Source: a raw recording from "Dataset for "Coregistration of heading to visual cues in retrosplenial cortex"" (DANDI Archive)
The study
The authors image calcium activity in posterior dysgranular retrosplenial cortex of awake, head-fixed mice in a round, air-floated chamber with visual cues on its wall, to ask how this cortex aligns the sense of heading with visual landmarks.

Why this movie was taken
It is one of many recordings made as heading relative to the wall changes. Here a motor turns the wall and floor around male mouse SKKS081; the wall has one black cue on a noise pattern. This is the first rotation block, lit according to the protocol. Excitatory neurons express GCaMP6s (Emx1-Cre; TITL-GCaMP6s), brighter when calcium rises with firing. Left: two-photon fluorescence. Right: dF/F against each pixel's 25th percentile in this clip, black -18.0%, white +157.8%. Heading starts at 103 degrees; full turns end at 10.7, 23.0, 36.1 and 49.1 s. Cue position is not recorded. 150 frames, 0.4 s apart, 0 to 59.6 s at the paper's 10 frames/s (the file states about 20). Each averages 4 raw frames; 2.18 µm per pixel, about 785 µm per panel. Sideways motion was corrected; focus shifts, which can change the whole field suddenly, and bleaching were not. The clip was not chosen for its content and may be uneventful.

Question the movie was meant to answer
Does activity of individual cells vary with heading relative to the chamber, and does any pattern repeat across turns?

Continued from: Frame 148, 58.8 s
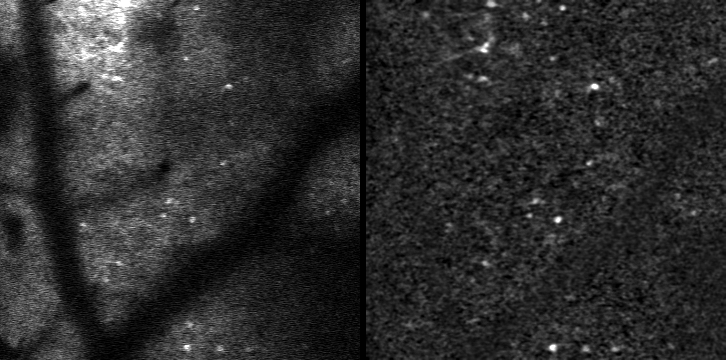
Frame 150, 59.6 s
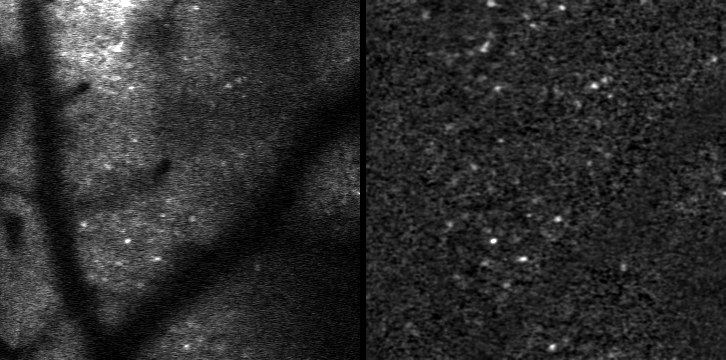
Two neurons in the lower wedge probably fire as the field-wide calcium rise peaks at 59.2 s, about 20% above the preceding quiet spell, and starts to subside. Both switch on by 59.2 s and stay in place at 59.6 s, one of them becoming the brightest in the wedge. Heading is then about 55 degrees, 85% through the fifth turn. The low-wedge neuron lit near this phase in the fourth turn lies at least 35 µm from either, so it is a different cell.

The brightest mid-wedge cell dims in place over 0.8 s, as does the cell below the right vessel, which fits real bursts. The branching cell near the top also fades, its thin processes first. The upper-right cell dims gradually while close neighbours appear.

Across the clip, the pattern of active cells resembles itself more once per full turn than at other headings, so heading, or the view that changes with it, helps to select which neurons fire. The small cell near the top beside the left vessel is the clearest case: it lit at about 40 to 60 degrees in turns one, two and five, and faintly in turn four. The effect is weak beside the changes from turn to turn, and many cells, including the bright one across the right vessel, follow heading only loosely.

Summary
Dysgranular retrosplenial cortex combines visual landmarks with heading signals. Here the head stays fixed while the wall turns, so vision changes without vestibular input. GCaMP6s showed a sparse, changing set of active excitatory neurons. Field-wide calcium rose three times: by nearly half from 0 to 1.2 s, by 18% to 44.4 s and by 20% to 59.2 s. Between these rises, cells fired staggered bursts, and a pair beside the left vessel stayed bright from about 5 to 10 s. A neuron across the right vessel was high from 1.6 to 9 s and 12.4 to 20.4 s, undetectable at 22.0 to 24.8 s, lit again from 27.6 to 32.0 and 34.8 to 37.6 s, then weak or absent. Signals typically rose within one or two frames and halved in about a second, and none of the bright ones was lost in a single frame. That fits firing and calcium clearance, with little need for focus shifts after the first seconds.

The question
Yes, in part: activity varies with heading, and a weak pattern repeats across turns. The set of active cells resembled itself most when heading differed by exactly one full turn, more than in any of 2,000 shuffles of turn alignment. The same held in a second recording of this mouse and field, and the two recordings' patterns matched best at the same heading; another mouse showed no clear effect. The clearest cell, near the top beside the left vessel, lit at about 40 to 60 degrees in turns one, two and five, and at 25 to 75 degrees in four passes of the other recording. A lower-wedge cell lit near 261, 264 and 243 to 267 degrees in turns one, two and four. The neuron across the right vessel rose and fell at similar headings in the first two turns, but fired out of place at 34.8 to 37.6 s and failed later. Cells varied greatly from turn to turn. The movie cannot say whether heading, the view of the cue or another signal locked to the turning chamber drives the repeat; a small focus change locked to rotation is not fully excluded.

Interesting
1. Several cells lit together near 30 to 65 degrees (8.8 to 10.0, 20.4 to 22.0 and 58.8 to 59.6 s), but few did so in turns three and four. Behavioural state may gate a view-related group. Freely moving mice have head-direction cells here, about 12% of units (PMC10932540). Confidence is moderate for the repeat, low for the gating. Test with more turns, darkness or a moved cue, and pupil and running records.

2. The neuron across the right vessel held its signal for about 8 s in turns one and two, longer than one burst should last, then weakened turn by turn. This could be persistent, broadly tuned firing that adapts or follows state, or slow drift out of focus. Confidence is low for the cause. Test with spike inference and repeated volumetric imaging.

3. The field-wide rises came at different headings (about 140, 350 and 40 degrees), so they do not follow the wall. The first accompanied the start of the recording, and another recording that began at its first frame lacked it. Arousal or locomotion is the likely cause. Confidence is low. Test with a calcium-independent red marker and behavioural video.

